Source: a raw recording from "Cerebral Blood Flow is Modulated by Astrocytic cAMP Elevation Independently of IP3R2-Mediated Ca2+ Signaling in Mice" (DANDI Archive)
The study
Astrocytes wrap the brain's blood vessels. The authors ask whether raising astrocyte cAMP changes vessel diameter, and whether that needs calcium release through IP3R2. bPAC, a bacterial enzyme that makes cAMP under blue light, is expressed in mouse cortical astrocytes by AAV.

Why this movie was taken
It is one of many recordings of bPAC and control mice given a 1 s blue-light pulse; it was not chosen for what it shows. Female, 12 weeks, awake; somatosensory cortex from above, one-photon macroscope. The file's strain field names an Itpr2 (IP3R2) mutant line; the caption does not confirm knockout, so genotype is unsure. Albumin-mScarlet labels plasma, so surface vessels are bright. Left: fluorescence. Right: smoothed change from the first 14 s (grey none, white brighter, black dimmer; ±5%). Two bright walls mean widening, two dark walls narrowing, one of each movement. Blue light: 14.2-15.2 s; its leak may dim all vessels. Clip 0-89.4 s, an excerpt, 0.6 s per frame (3 raw frames averaged). Small sideways shifts were corrected and broad brightness changes divided out. Scale not recorded.

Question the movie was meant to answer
Do surface vessels change diameter after the blue light, and if so which, when and in which direction?

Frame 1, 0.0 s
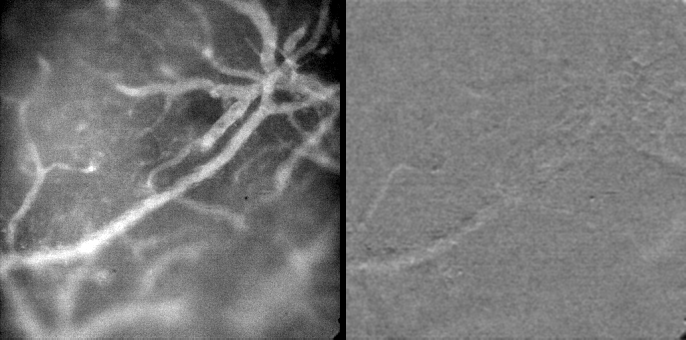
The brain surface is supplied by pial arteries, whose smooth muscle sets their calibre, and drained by thin-walled veins that mostly follow flow and pressure passively. Here albumin-mScarlet in the plasma outlines a long trunk, a second vessel running beside it, and finer branches converging on a hub. Plasma label alone does not separate arteries from veins, and the blurred vessels beyond the trunk probably lie out of focus.

The astrocytes are unlabelled and unseen. Their processes reach the vessels as endfeet or, at the surface, through the glia limitans, from where they could release signals that relax or contract smooth muscle. Blue light will make bPAC raise cAMP inside these astrocytes, testing whether that alone shifts vessel tone. If this mouse lacks IP3R2, a response would not need calcium release through that receptor, but its genotype is unsure.

Now, 14 s before the light, the vessels are at rest and close to their baseline calibre: the change map is nearly flat. The trunk's far part and the thin forked vessel beside it are slightly brighter than their baseline average, with a darker edge along part of the trunk. This could be a slightly fuller lumen from spontaneous vasomotion, but a small brain shift in an awake mouse could also produce it.

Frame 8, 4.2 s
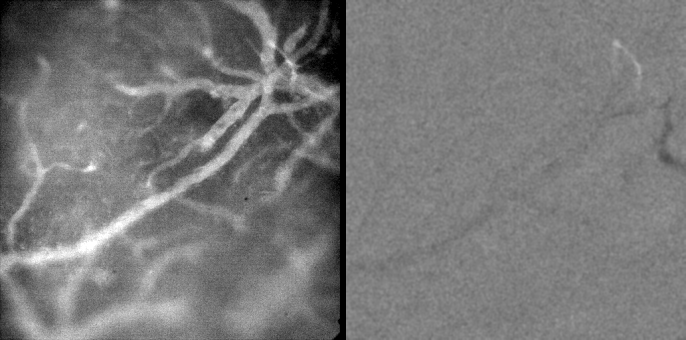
The vessels are still in their resting state, 10 s before the light, so nothing here can be due to bPAC. The slight brightening of the trunk and the forked vessel has faded and the trunk is now faintly darker than its average. Such a small reversal fits resting vasomotion or brain movement, and shows how far the baseline wanders by itself.

Two local changes build from about 3.6 s. A thin vessel crossing near the hub brightens along its length, while a kinked path among the branches beyond the hub dims. Because they go opposite ways, an overall brightness drift cannot explain them, and neither shows the paired walls of a clear diameter change. The label is in plasma, so red cells exclude it: probably the thin vessel is passing a plasma-rich stretch with fewer red cells, and the dimmed path holds more red cells or has narrowed slightly. A small local tissue or focus shift remains possible.

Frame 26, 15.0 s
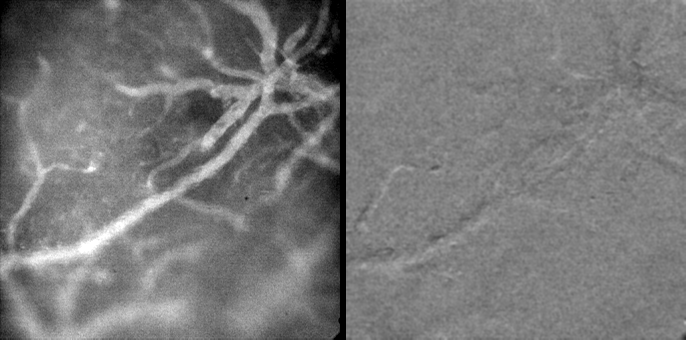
The astrocytes are now 0.8 s into the blue pulse, so bPAC should be starting to make cAMP, but the vessels show no clear change of calibre yet. The trunk has gained a dark edge on one side and a bright edge on the other, and the forked vessel is similarly lopsided. That pattern means the brain surface has shifted slightly, perhaps because the awake mouse moved at the flash. The vessels around the hub are somewhat dimmer, which stray blue light could explain. A relaxing or contracting artery would show matching walls, and smooth muscle usually needs a second or more to act on a new signal.

Before the light, the vessels were quiet but not still. The brightened thin vessel and the dimmed path had both returned to baseline by 6.0 s. At 8.4 s the trunk narrowed by about 5%: both its walls darkened together with the side branch, the forked vessel and the curved hub branch, and calibre recovered by about 9.6 s. Several connected vessels narrowing together while the neighbouring vessel did not fits a brief rise in arterial tone. Resting muscle therefore makes swings of about 5% by itself, and any response must be larger or last longer than that.

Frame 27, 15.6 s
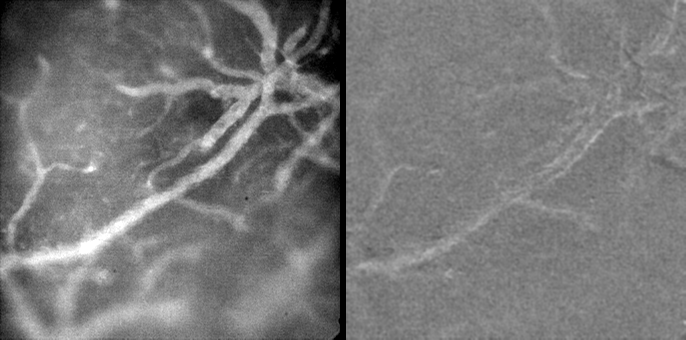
The trunk now appears to be starting to widen, about 1.4 s after the blue light came on and just after it went off. Toward the hub, both of its walls brighten as two roughly parallel lines, one stronger than the other, while its far part and the side branch brighten across their width. A fuller lumen would do both, putting labelled plasma where tissue was and deepening the column of plasma seen from above. The lopsided edges of the previous frame have largely gone, which supports a brief brain shift then.

If this is widening, smooth muscle in the trunk is probably relaxing, which would suggest an artery. Astrocytic cAMP could be driving it, but so could arousal at the flash, and the onset is fast. The changes are faint: the unequal walls could include residual movement, and the end of the light leak could contribute to brightening. Whether it persists and grows will be the test.

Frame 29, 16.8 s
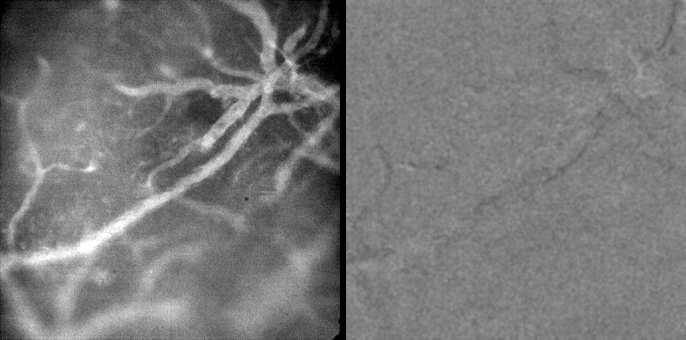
The trunk has not kept widening. It was about 10% wider than rest at 15.6 s, only about 2% wider at 16.2 s, and is now about 2% narrower, with a faintly dark wall facing away from its neighbouring vessel. A bPAC signal that builds up in astrocytes should hold or enlarge the lumen, not lose the gain within a second, so this was not the start of a steady cAMP response.

It may still have been a brief real dilation. Both walls, the far part and the side branch brightened together, and in a control mouse of the same study arteries also widened for about 2-3 s just after the flash. Arousal, a response to the light itself, or a small movement could all do this without bPAC. A narrowing is not shown now, since the opposite wall has no matching dark line.

The vessels are thus near resting calibre 2.6 s after light onset, with slight dimming and brightening around the hub. That does not rule out a slower response. In neurons, cAMP-driven currents after a brief bPAC pulse took about 10 s to halve (PMC8522238), so astrocytic cAMP may still be raised here.

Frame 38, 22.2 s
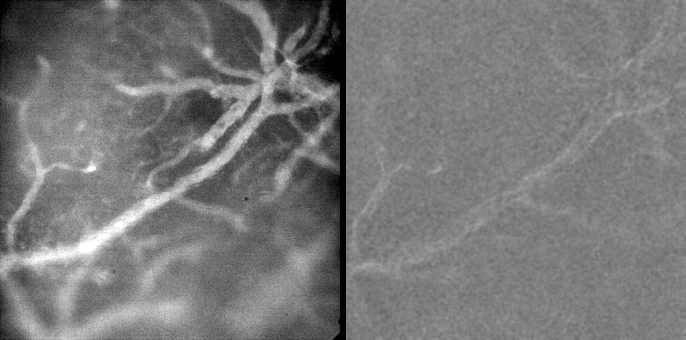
The trunk is now about 6% wider than at rest, 8 s after light onset. Both of its walls are bright along much of its length, and the side branch, the forked vessel and branches at the hub brighten too. Smooth muscle relaxing, if the trunk is an artery, would do this, and the delay suits a signal passed from astrocytes with raised cAMP better than the flicker at 15.6 s did. The gain is only slightly beyond the resting swings, however.

The path there was not steady. The trunk narrowed from 19.2 s and was about 9% below rest at 19.8 s, when two dark walls ran along it and the side and curved branches dimmed; one dark wall remained at 20.4 s, and faint brightening began at 21.0 s. This repeats the pre-light narrowing at 8.4 s, only deeper, so vasomotion or arousal may drive both phases, and persistence must decide.

The thin vessel near the hub brightened again while the kinked path beyond it dimmed, both most strongly as the trunk narrowed, and both then faded. Their timing links them to arterial tone: reduced inflow probably changed the mix of plasma and red cells in these small vessels. A similar pair of changes at 4.2 s, before the light, shows that bPAC is not needed for it.

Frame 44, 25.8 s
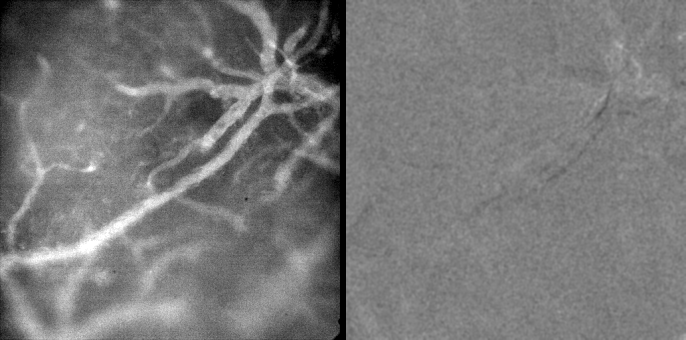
The trunk's widening proves brief. It peaks at 22.8 s, 8.6 s after light onset, about 10% above rest, when both walls form the clearest paired bright lines so far and the side branch, the forked vessel and branches at the hub brighten too. By 24.0 s most of that is gone. A faint, mostly one-sided brightening recurs at 24.6 s, and by 25.8 s the trunk is about 4% narrower than rest, with the darker line along the wall facing away from its neighbour. The thin vessel near the hub brightens as this happens, as it did in the narrowing at 19.8 s, so arterial tone has probably risen again, with some sideways shift mixed in.

The trunk is therefore swinging between narrow and wide, not yet holding a new calibre. The sequence from 19.8 to 25.8 s, with about 6 s between its low points, suggests vasomotion or repeated brief arousal, larger than the swings before the light. If cAMP in the astrocytes were steadily relaxing smooth muscle, the lumen should stay wide for longer. A slower bPAC effect remains possible, but no sustained change of calibre is visible yet.

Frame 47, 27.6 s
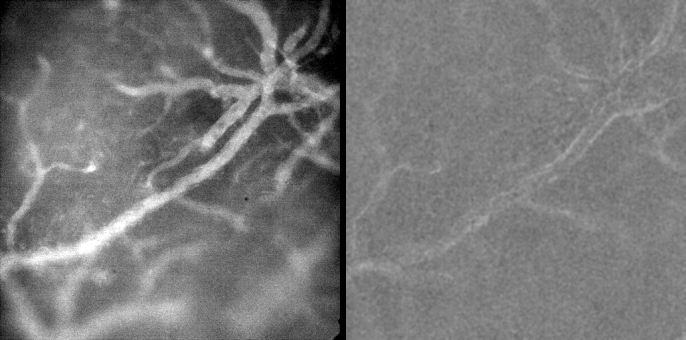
The trunk widens again, to about 9% above rest, 13.4 s after light onset. At 26.4 s it was still about 4% narrower than rest, darker along the wall facing away from its neighbour, with a short bright strip near the hub that a slight shift could add; at 27.0 s it was nearly at baseline. Now both walls are bright along much of its length, and the side branch, the forked vessel and branches at the hub brighten too. The widening at 22.8 s was therefore not a lone episode.

If the trunk is an artery, its smooth muscle is probably relaxing intermittently, through vasomotion or arousal, perhaps around a slowly falling tone that astrocytic cAMP could promote. The change is fast for smooth muscle, but the neighbouring vessel keeps its width and its sharp edges, so a focus change explains it poorly; brain movement may sharpen the steps.

A thin kinked vessel at the hub brightened most at 26.4 s, when the trunk was narrow, and faded as the trunk widened. This opposite timing, seen also at 19.8 s, suggests that its share of plasma and red cells follows arterial inflow.

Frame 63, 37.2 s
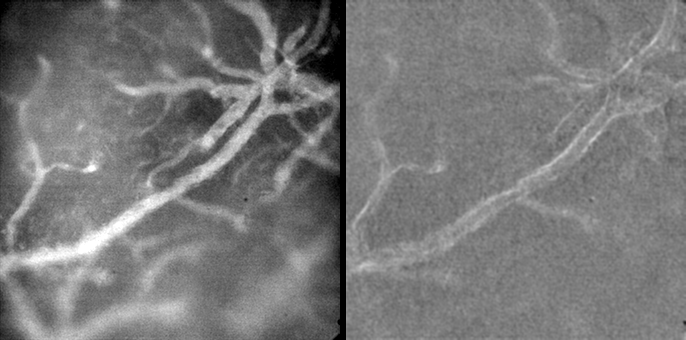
The trunk is now widening in a more sustained way, to about 16% above rest, its clearest dilation so far, 23 s after light onset. The widening at 27.6 s had gone by 30.6 s, when the trunk was at resting calibre. Brightening returned by 32.4 s, was stronger along the trunk at 34.2-34.8 s, eased slightly at 35.4 s, and now both walls form sharp, continuous paired lines. The side branch, the forked vessel and several hub branches brighten too.

This build-up over about 5 s, without a return to rest between steps, suits smooth muscle relaxing better than a jolt of the brain. The neighbouring vessel has gained only a faint line along its outer wall and about 2% in width, so a focus change explains the difference less well; the trunk and its branches are probably arterial, the neighbour perhaps a vein that is starting to fill. A slow signal from astrocytes with raised cAMP could lower tone this late, although arousal or slow vasomotion could as well. The brief widenings at 22.8 and 27.6 s could be the unsteady start of a slower response.

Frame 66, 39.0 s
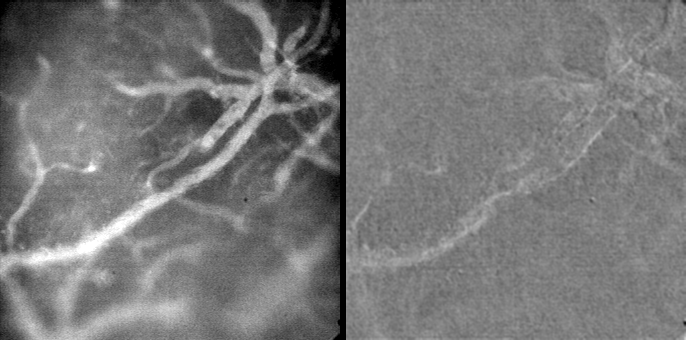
The trunk's widest phase passes, but the trunk has not returned fully to rest. The dilation peaks at 37.8 s, 23.6 s after light onset, nearly a fifth wider than rest, when both walls, a branch at the hub and the side branch are brightest. The walls are still paired at 38.4 s, though the side branch is already fading. At 39.0 s the trunk is still about 6% wider: near the hub mainly the wall facing away from its neighbour stays bright, and the far part remains bright across its width.

At the peak the neighbouring vessel did not swing with the trunk, which strengthens the case for real widening of a probable artery over a focus change. Smooth muscle was probably regaining part of its tone, and the sharp, one-sided loss after 38.4 s suggests that a small brain shift contributed. The trunk has now been wider than rest in every frame since 31.2 s, so a slower dilation may lie under the swings. Repeated peaks several seconds apart resemble vasomotion. They are larger than the roughly 5% swings before the light, so astrocytic cAMP could be both lowering tone and enhancing them, but arousal could too.

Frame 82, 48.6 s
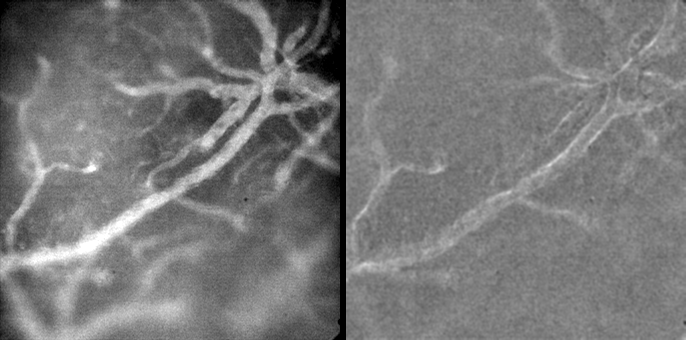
The trunk widens again, to about 15% above rest, 34 s after light onset, and the widening now runs continuously through its junction near the hub. It starts from an artery that was already dilated. After a dip almost to rest at 40.2 s, the trunk stayed about 5-11% wider from 40.8 to 45.6 s, with both walls patchily bright. Its walls brightened again at 46.8 s, eased at 47.4 s, and now form paired lines that continue into a branch at the hub, while the side branch and the forked vessel brighten too.

The trunk has thus kept a wider calibre for most of the time since 31 s, with swings on top. A lasting fall in tone across one connected tree fits smooth muscle relaxing together. In other work, such coordination comes from electrical coupling through endothelium and muscle, or from a shared nerve or arousal signal. The neighbouring vessel does not swing with the trunk: its outer wall has stayed bright since about 43 s and it is about 3% wider, as a vein filling slowly with the extra inflow would be.

The last two large peaks lie about 11 s apart, with smaller ones between them. Astrocytic cAMP could explain the held dilation by its delay and length, but a long arousal response remains possible.

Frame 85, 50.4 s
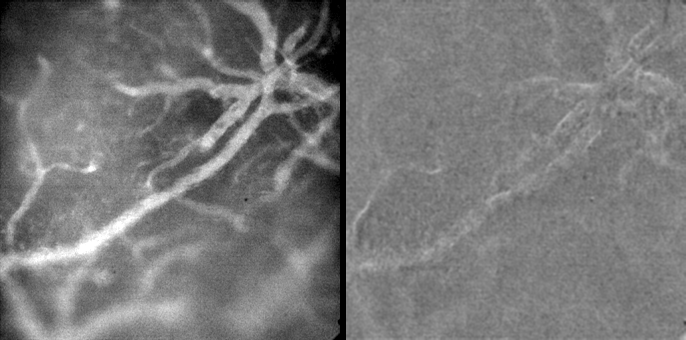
The trunk's smooth muscle is probably regaining tone, ending this peak but not the whole dilation. The widening peaks at 49.2 s, 35 s after light onset, nearly a fifth above rest, when both walls form sharp paired lines into the junction at the hub. The walls stay paired at 49.8 s while the side branch is already fading, and at 50.4 s the trunk is still about 6% wider than rest. The loss in about 1.2 s is faster than the rise and resembles the end of the 37.8 s episode, so a small brain shift may have sharpened it.

A branch curving into the hub fades with the trunk, as a connected arterial tree would. The neighbouring vessel keeps its bright outer wall through the trunk's rise and fall, which fits a vein that has filled slowly and does not share this tone.

The last two large peaks are 11.4 s apart and almost equal in size. Between them the trunk stayed wider than rest, so a dilation of roughly 8% on average has now lasted about 19 s, with swings above and below it. A cAMP effect could act on both the average tone and the size of the swings; arousal remains possible.

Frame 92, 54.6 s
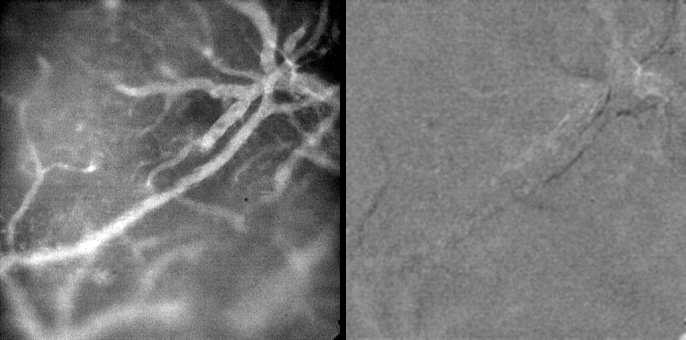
The trunk widens once more and then falls below resting calibre, for the first time since about 30 s. From about 2% above rest at 51.0 s, one wall brightens at 51.6 s, and at 52.2-52.8 s both walls are bright into the hub, with the trunk 11-13% wider. By 53.4 s only 4% is left, and now the trunk is about 5% narrower than rest. Its wall facing away from its neighbour is clearly dark, the other only faintly, and the side branch and several hub branches dim. Arterial muscle is probably contracting, with some brain shift making the walls unequal.

The neighbouring vessel argues against a general focus change: its outer wall stays equally bright from 51 to 54.6 s while the trunk goes from wide to narrow. The hub brightens as the trunk narrows, as in earlier low phases. The fall takes about 2 s, fast for smooth muscle, so movement or arousal in the awake mouse may contribute. This peak follows the last by only 3 s, so a regular 11 s rhythm is doubtful. The held dilation of the previous 20 s, plausible as a transient cAMP effect, is broken here, 40 s after light onset.

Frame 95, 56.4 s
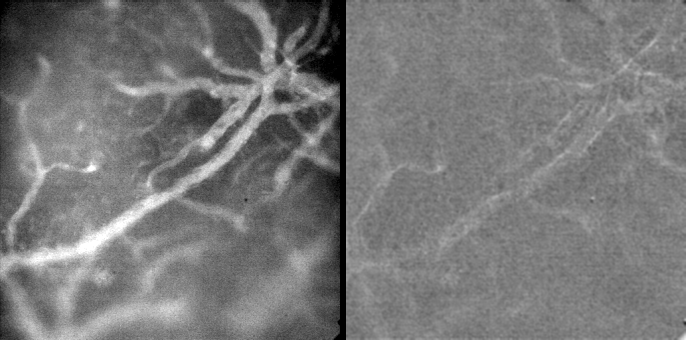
The trunk goes from clearly narrow to slightly wide within 1.2 s, probably a real swing of arterial tone with some brain movement mixed in. At 55.2 s it was about 8% narrower than rest: the wall facing away from its neighbour was strongly dark and the other wall more faintly so. The side branch, forked vessel and several hub branches dimmed together, while the neighbouring vessel kept its bright outer wall. A change confined to one connected tree fits contraction of arterial muscle better than a focus change; the unequal trunk walls suggest a small shift as well. The thin vessel near the hub brightened and the kinked path dimmed, as in earlier narrow phases.

By 55.8 s the trunk was back at resting calibre. Now it is about 6% wider, with both walls faintly bright, and the side branch, forked vessel and hub branches have reversed with it. The swing is larger than those before the light. At 42 s after light onset, the dilation held between 31 and 53 s has given way to swings on both sides of rest, so tone is no longer steadily low.

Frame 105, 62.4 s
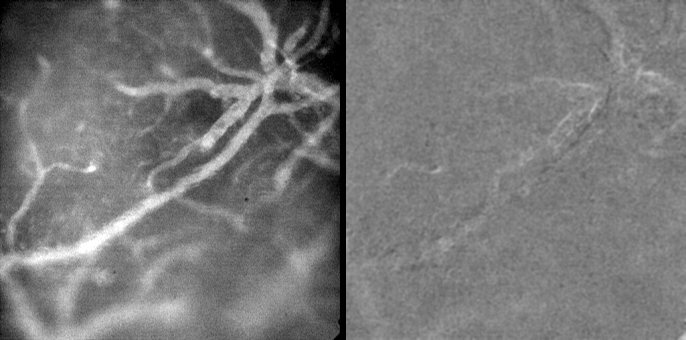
The trunk dilated once more and has now regained tone. From the brightening at 56.4 s, its walls form paired lines by 57.6 s and peak at 58.2 s, 44 s after light onset, about 14% above rest, with the side branch and forked vessel brighter too; the gain fades through 59.4-60.0 s and is mostly gone by 60.6 s. A rise and fall of about 2 s each suits arterial smooth muscle better than a jolt. The peak follows that of 52.2 s by 6 s, so the swings are irregular but frequent.

The neighbour behaves differently. It is about 4-5% wider than at rest, and its outer wall has stayed bright through the trunk's swings, strongest at 60.6-61.8 s. Now its inner wall is bright near the hub as well, while the trunk's facing wall is dark. If the neighbour is a vein, it has probably filled slowly and passively after the arterial dilation, and its inner wall moves into the space the narrowing trunk leaves; a small shift could contribute. The trunk is back at rest, and its average calibre is lower than between 31 and 53 s.

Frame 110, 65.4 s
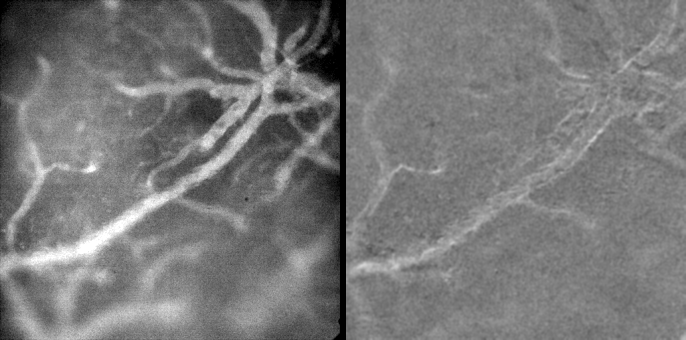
The trunk is dilating again, to about 11% above rest, 51 s after light onset, probably as arterial smooth muscle relaxes. After faint, lopsided edges at 63.0 s, its far part brightens weakly at 63.6 s, wavers at 64.2 s, then gains clearly through 64.8 s to now. The far part is bright across its width, as a deeper plasma column would be. Toward the hub both walls brighten.

The thin arm of the forked vessel was already bright at 62.4 s and strengthens before its stem and the side branch join. A vessel leaving the hub opposite the trunk now shows paired bright walls too. This staggered spread fits relaxation across connected arteries better than one jolt, though the sharp last step could include some movement. The neighbour stays about 4-5% wider than rest, with a bright outer wall, and does not follow the trunk's rise: a filled vein would change this slowly.

The 58.2 s peak was about 7 s ago, so the swings recur irregularly. Astrocytic cAMP could enlarge them, but arousal or vasomotion remains possible.

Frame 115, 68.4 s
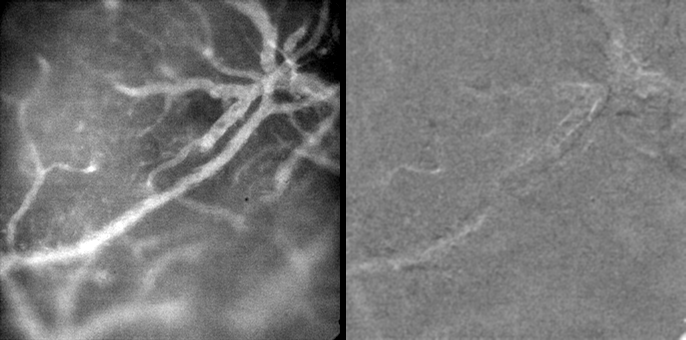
The trunk's smooth muscle is probably regaining tone after another brief dilation. The widening holds at about 9-11% from 65.4 to 66.6 s, then fades through 67.2 s, when streaky edges suggest some brain movement, and by 68.4 s the trunk near the hub is at resting calibre. Its far part and the forked vessel's thin arm stay faintly bright. The vessel leaving the hub opposite the trunk holds its bright wall until 67.8 s and loses it with the trunk, so the two probably belong to one artery crossing the hub.

The neighbour again gains a bright inner wall as the trunk narrows, while its outer wall was bright all along; its side branch and a thick vessel beyond the hub brighten too. This repeats the pattern of 62.4 s. The steady outer wall suggests a vein that stays filled, and the changing inner wall suggests that it yields to the swelling artery beside it and moves back as the artery narrows, although a small shift could do the same. At 54 s after light onset, the trunk swings between rest and about 10% wider, a weaker average dilation than at 31-53 s.

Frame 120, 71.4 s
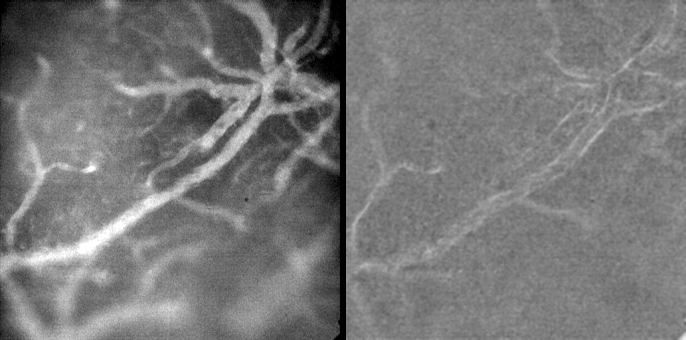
The trunk's smooth muscle is probably relaxing again, 57 s after light onset, and the widening runs through the hub. The trunk is at resting calibre at 69.0 s. A short stretch of its wall facing away from the neighbour then brightens from 69.6 s and the forked vessel's stem joins. By 71.4 s the trunk is about 11% wider, and both walls form continuous paired lines into a branch at the hub, with the side branch brighter too. The curved branch and the thin vessel leaving the hub strengthen more gradually, from about 69.6-70.2 s. A build-up over about 2 s across connected vessels fits arterial relaxation, though the sharp last step could include some movement.

The neighbour's outer wall stays bright as the trunk widens, as a slowly filled vein would keep it. The thick vessel beyond the hub and the thin vessel beside it brightened most at 69.0 s, while the trunk was at its low point, and quickly faded, so they too seem to change opposite to arterial calibre; a small shift could add to this. The trunk's swings still recur irregularly; cAMP could enlarge them, as could arousal or spontaneous vasomotion.

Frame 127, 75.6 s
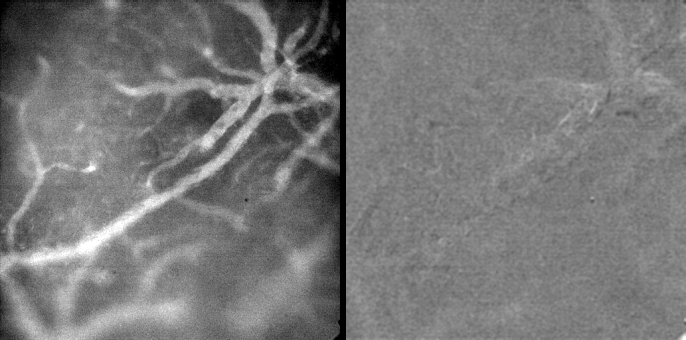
The trunk's smooth muscle is probably regaining tone, and this time more gradually. The trunk's paired walls and its side branch are still bright at 72.0 s; the trunk is about 6% wider through 72.6-73.8 s, 4% at 74.4 s, and at rest by 75.6 s. A loss spread over about 4 s fits arterial muscle better than the abrupt endings at 39.0 and 50.4 s.

The neighbour does not follow this decline. Its outer wall, bright through the trunk's last rise, stays bright through 75.0 s, with the vessel about 4% wider than rest. Its inner wall is only faintly bright until 75.6 s, when it strengthens as the trunk narrows. This fits a vein that filled slowly after the arterial dilation and empties slowly, pushed a little by the artery beside it.

The curved branch and the vessel leaving the hub opposite the trunk stay brighter until 75.0 s, then drop within 0.6 s as a short dark patch strengthens on a nearby hub branch. They fade with the trunk, so a rise in arterial tone is likely, perhaps sharpened by a small shift. At 61 s after light onset, the extra width of the trunk has nearly gone, as the end of a slow dilation would look.

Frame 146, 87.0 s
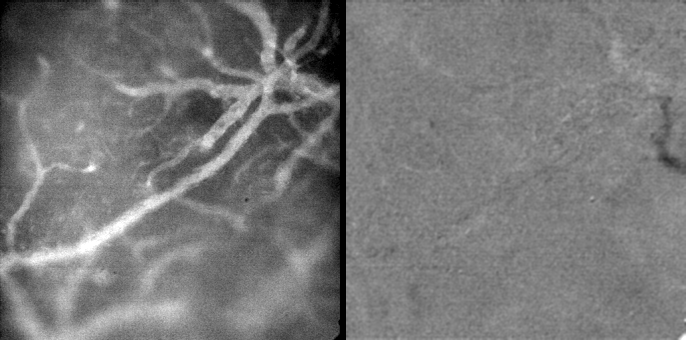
The trunk makes smaller swings around resting calibre, and a vessel beyond the hub then changes its contents. At 76.2 and 79.2 s the trunk is about 4% narrower than rest: dark lines follow parts of both its walls and the side branch and several hub branches dim. From 80.4 to 82.8 s it is about 5-7% wider, clearest at 82.8 s, 69 s after light onset, when both walls brighten and the far part fills. By 84.0 s that gain is lost. At 86.4 s the trunk narrows again by about 7%, with both walls dark and the side and curved branches dimmer, and now it is only about 2% below rest. The average dilation has therefore ended, while swings like those before the light continue.

The kinked path beyond the hub starts to darken at 85.8 s, and at 86.4 s it and the hub branch leading to it are dark together with the narrowed trunk. It is darkest now, after the trunk has largely recovered. The albumin label there has probably been displaced by densely packed red cells as inflow fell and flow slowed or switched source; local narrowing is possible. It also dimmed in several earlier low phases of the trunk, and at 4.2 s before the light, so this does not need bPAC.

